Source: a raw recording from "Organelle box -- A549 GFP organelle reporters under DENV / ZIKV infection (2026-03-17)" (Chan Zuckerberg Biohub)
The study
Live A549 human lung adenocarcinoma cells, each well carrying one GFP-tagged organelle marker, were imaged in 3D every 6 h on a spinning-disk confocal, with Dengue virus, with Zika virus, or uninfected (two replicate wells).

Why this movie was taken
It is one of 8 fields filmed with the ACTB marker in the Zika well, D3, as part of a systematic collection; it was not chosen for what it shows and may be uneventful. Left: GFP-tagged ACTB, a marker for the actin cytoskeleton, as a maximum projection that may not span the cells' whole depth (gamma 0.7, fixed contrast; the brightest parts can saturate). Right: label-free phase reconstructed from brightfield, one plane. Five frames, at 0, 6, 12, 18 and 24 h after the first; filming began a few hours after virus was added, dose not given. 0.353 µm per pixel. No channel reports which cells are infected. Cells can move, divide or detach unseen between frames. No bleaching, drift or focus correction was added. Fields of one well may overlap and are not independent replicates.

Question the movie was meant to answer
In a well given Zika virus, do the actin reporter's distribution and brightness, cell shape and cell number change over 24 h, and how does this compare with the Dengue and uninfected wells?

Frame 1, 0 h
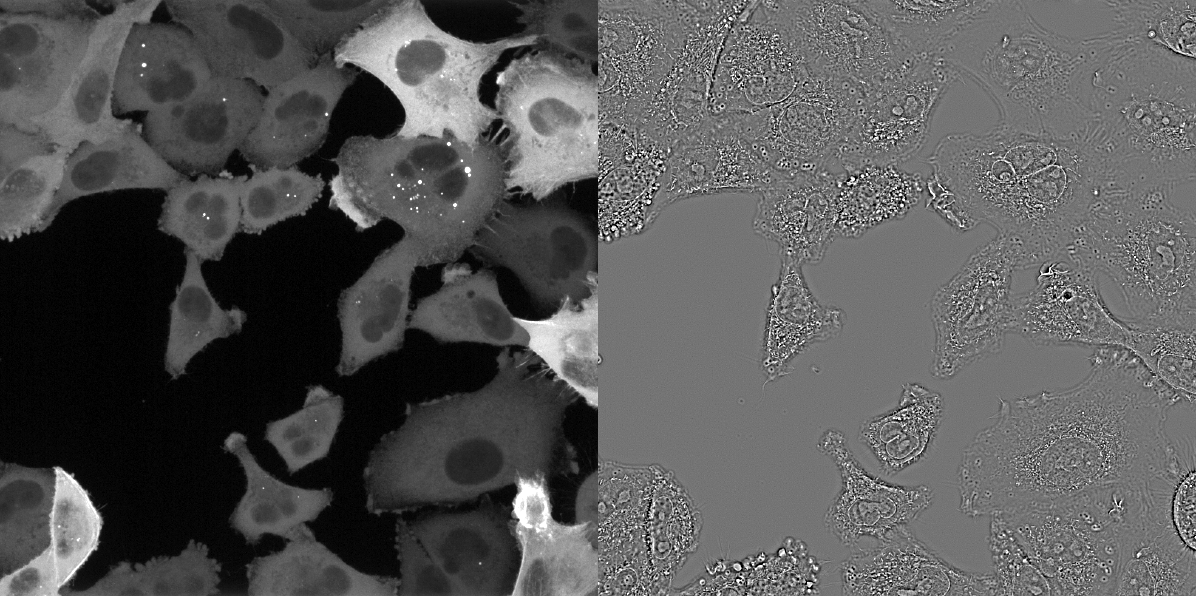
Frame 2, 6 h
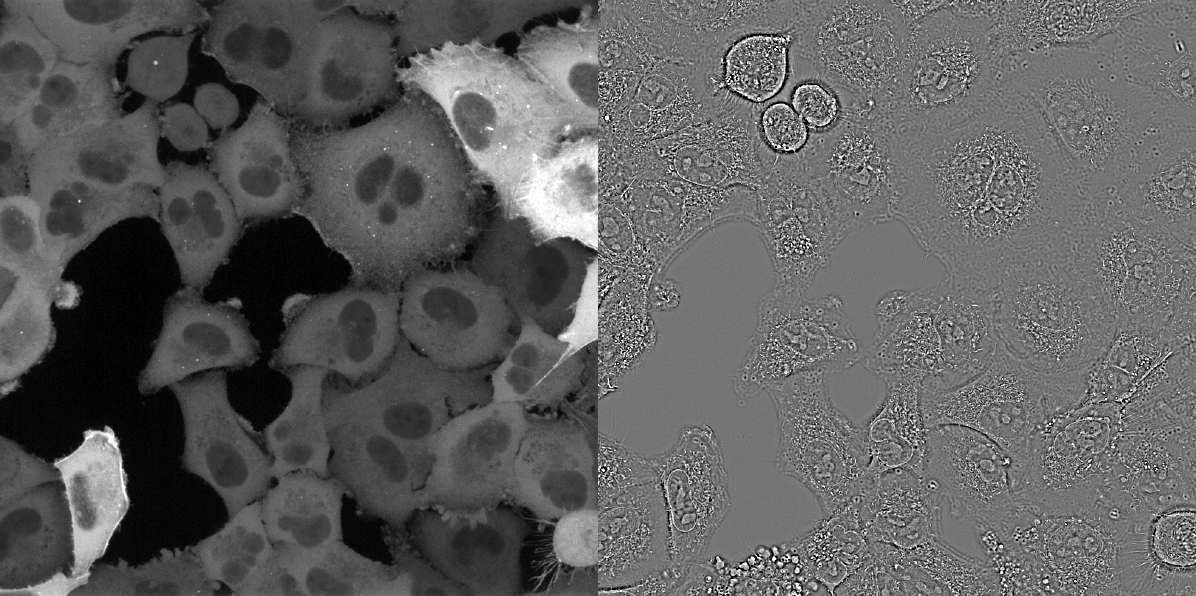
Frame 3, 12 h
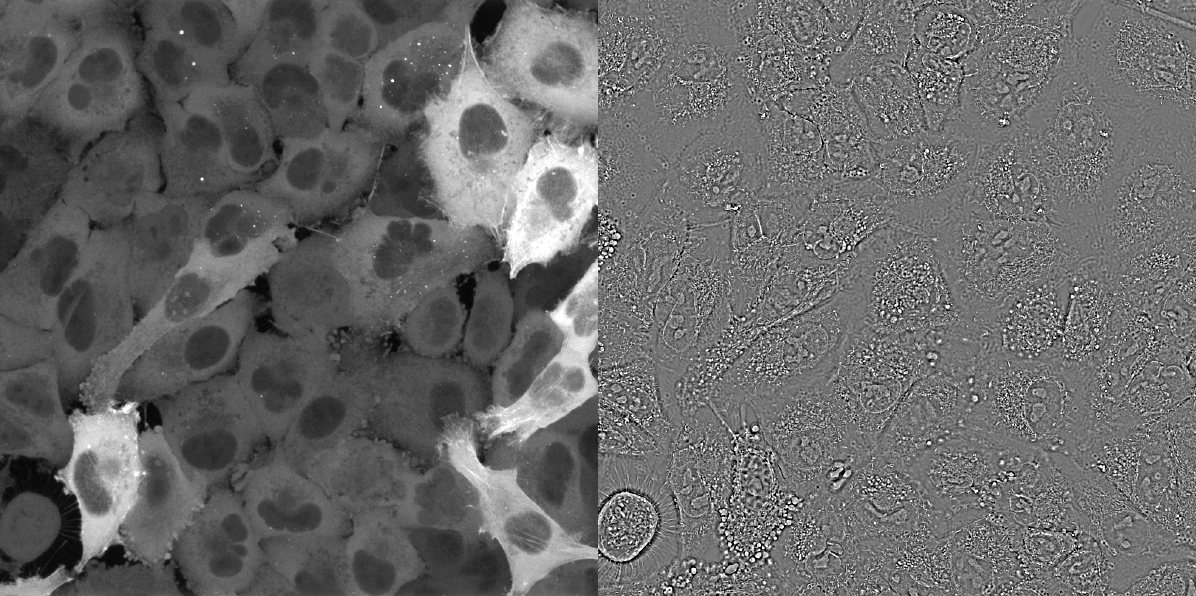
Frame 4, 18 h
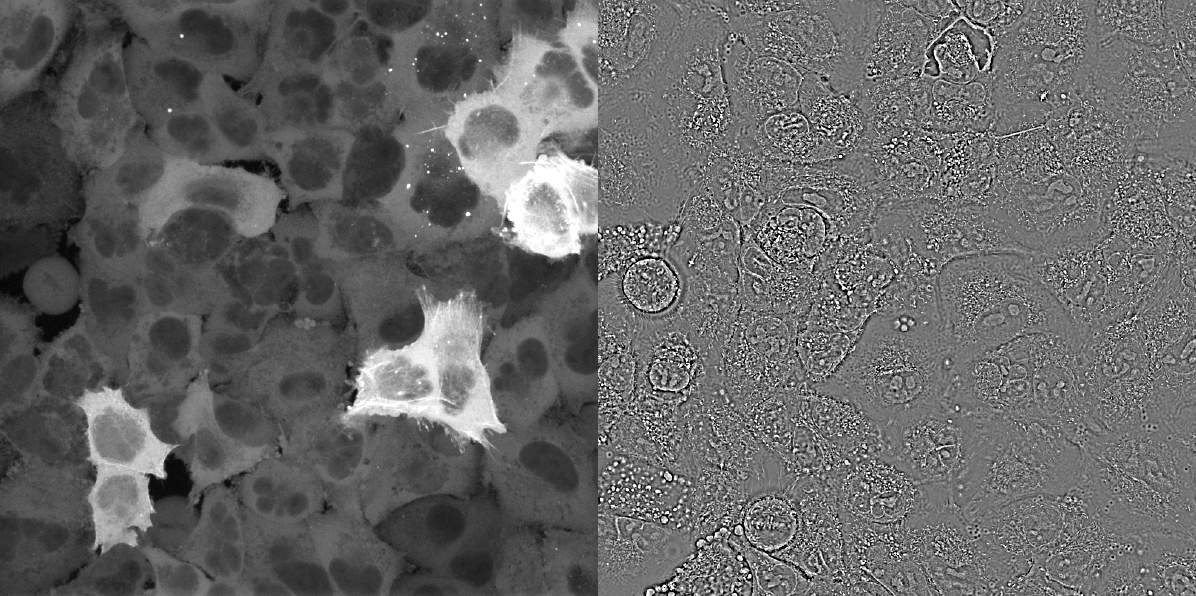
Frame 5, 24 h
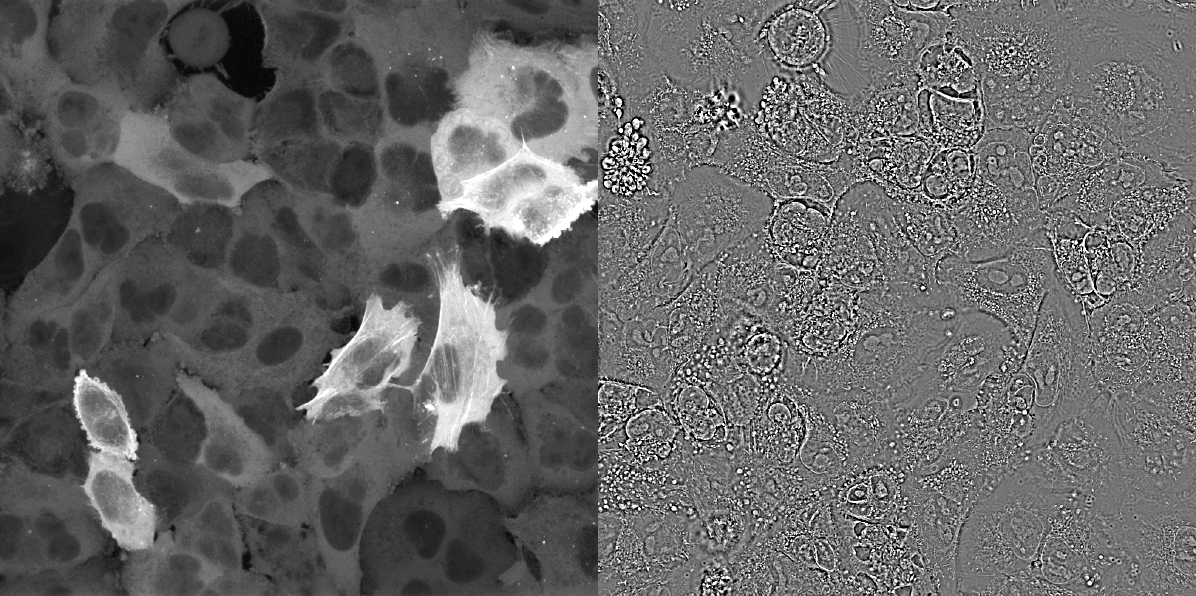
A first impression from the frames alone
Sharp-bordered, compact cells seem to arise at fixed foci and enlarge there. In phase, a sharply outlined refractile structure at the top edge at 18 h, and possibly a milder bordered cell there at 12 h, lies at about the same place as a column of compact, clear-pocketed cells at 24 h. The concentric, sharp-edged profile at left-centre at 18 h likewise coincides with a larger sharp-bordered cluster at 24 h, while the far right and lower right remain mostly smooth. Inference: the change may spread from early cells to neighbours, as expected from local virus spread or contact-dependent stress. Other explanations are local crowding, sorting of compact cells, or two coincidental matches. The notes treat the rise as a field-wide percentage and do not examine its spatial origin.

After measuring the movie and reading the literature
Two sites keep altered cells; spread not shown
In this Zika-well film two patches that look abnormal at 18 h still look abnormal at 24 h, and one of them gains altered neighbours, but only 3 of the 18 altered cells scored at 24 h lie near these two patches, and tests do not show the change spreading outward.

The reader proposed that sharply bordered, compact cells begin at fixed spots and that the spots grow, perhaps because virus or stress passes to neighbours. The test that matters most came out against this: of 18 altered cells scored at 24 h, 3 lie within 28 µm of the two named 18 h cells, with 1.8 expected by chance, and once the presumed same cells are dropped it is 1 of 16 against 1.3. Scoring was not blind.

Part of the observation stands. At the top edge a cell wrapped in a sharp outline with clear pockets at 18 h is still there at 24 h; the arrangement of four cells in GFP is conserved, and the cells below it gain pockets. At left-centre a single dim ball persists at about the same size (380 and 410 µm2) with a sharper edge, but does not become a larger cluster. So 1 of 2 sites gains neighbours. Similar cells appear at lower left, bottom and far right, the last without an 18 h precursor.

The general rise is better supported. Coarse phase texture increases from 18 to 24 h in 3 of 3 Zika fields (main 1.44 to 3.56%) and falls in 2 of 2 uninfected fields; one Dengue field rises as much as the weakest Zika field, and that Zika field hardly rises by cell count (1 to 2). All Zika fields come from one well.

Does it spread? A cell's own 18 h texture predicts its 24 h texture (0.58), while its surroundings add 0.18, borderline at p=0.05-0.07. The effect fades with a wider gap (0.08, p=0.17), and runs as strongly backward in time (0.25). Neither other Zika field is significant (p=0.30 and 0.18), though both are positive. Moderate planted spread would have been found in at least 90% of runs, weak spread in only 40-69%. Weak spread therefore remains open.

I infer persistence of altered cells plus a late, scattered rise, with mild clustering perhaps from crowding or kinship. A single phase plane may add to the sharpening. Infection, cause and mechanism are untested.

The record has no paper. The nearest paper opened films growth of lesions from founder cells in plaques of other viruses, and Zika damage in A549 has been followed live. Nothing demonstrated here is new; even confirmed spread would be expected. Interest is low.

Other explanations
Likelihoods below are for a contribution and are not exclusive, except that 1 competes with the best explanation.
1. Local spread of virus or contact-dependent stress (about 10-15%). For: 1 of 2 named sites gains altered neighbours; positive forward coefficients in 3 of 3 Zika fields. Against: 1 of 16 new cells near the named cells vs 1.3 expected; no other Zika field significant; reverse test at least as strong in 2 of 3 Zika fields (main 0.25, ZIKV_8 0.20; ZIKV_1 is the exception, 0.08 vs 0.17); 6 h is short for a new infection to become visible (general knowledge).
2. Crowding or kinship behind the clustering (about 40%). For: a compact pair at the top site at 12 h where one cell is seen at 6 h, division not seen; density partial r=0.28 in main; uninfected1_8 also shows texture clustering at 24 h, r=0.51. Against: density r=-0.16 and -0.06 in ZIKV_8 and ZIKV_1; uninfected2_3 shows no clustering at 24 h (0.04); uninfected fields do not rise.
3. Chance match at left-centre as a focus (about 30%). For: p=0.26 for 3 of 18 near the named pair. Against: a like-sized ball persists there.
4. Focus or one-plane phase making taller cells look sharper (contributory, about 30%). For: single plane. Against as sole cause: flat cells remain sharp in the same frame, and some pockets are dark in GFP.

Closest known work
Nearest opened: PMC8310316 (passages). Live imaging of plaques in Vero cells (VSV, yellow fever virus, HSV-1); change begins in founder cells and passes to neighbours in waves over 72-120 h. Same: foci growing from early cells. Differs: overlay, DNA dyes, other viruses and cells. Left as new here: nothing demonstrated; a 6 h neighbour effect in Zika-treated A549 phase images is only a lead.
PMC9431523 (opened in passages): real-time impedance and light microscopy of Zika cytopathic effect in A549. Same virus and cell; population signal, no spatial origin in passages read.
PMC7349056 (opened in passages): Zika in A549; confluency of wild-type cells unaffected over 6 days at MOI 0.1. No focus mapping in passages read.
PMC9555206 (opening of abstract, not opened): Zika-induced vacuoles as a paraptosis sign in neural progenitors; similar look possible, cell type differs.
PMC10723532 (abstract, not opened): Zika NS1 induces tunnelling nanotubes passing viral material to neighbours; a possible route, untested here.
PMC11166935 (abstract, not opened): label-free single-cell imaging of SARS-CoV-2; method resemblance only.

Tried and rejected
Needed and not possible: blind scoring by a second reader, cell tracking at short intervals, viral antigen staining, independent Zika wells. 
Tried: phase registration failed (random large shifts). Whole-map correlation with shifted maps (main r=0.24) was rejected as evidence of foci: uninfected fields are positive too at 18->24 h (0.17, p=0.006; 0.09, p=0.13) and empty areas inflate it. Simple permutation ignores spatial autocorrelation and was replaced by shifted maps; the main 12->18 h effect then fell from p=0.008 to 0.093. The reverse test is itself imperfect: it is also significant at 18->12 h in DENV_2 (0.33) and uninfected1_8 (0.19, p=0.043), so backward association arises without spread. Automatic nuclear points are imperfect (lobes and gaps counted). The texture measure also counts rounded, dividing and dead cells.
Could display or projection produce it? The phase panel is one plane, not a projection, so height and focus can sharpen or hide borders; this may add to the 24 h sharpening and cannot be excluded cell by cell. GFP is a maximum projection with saturation and was used only to match cells. Six-hour sampling could hide replacement of cells.

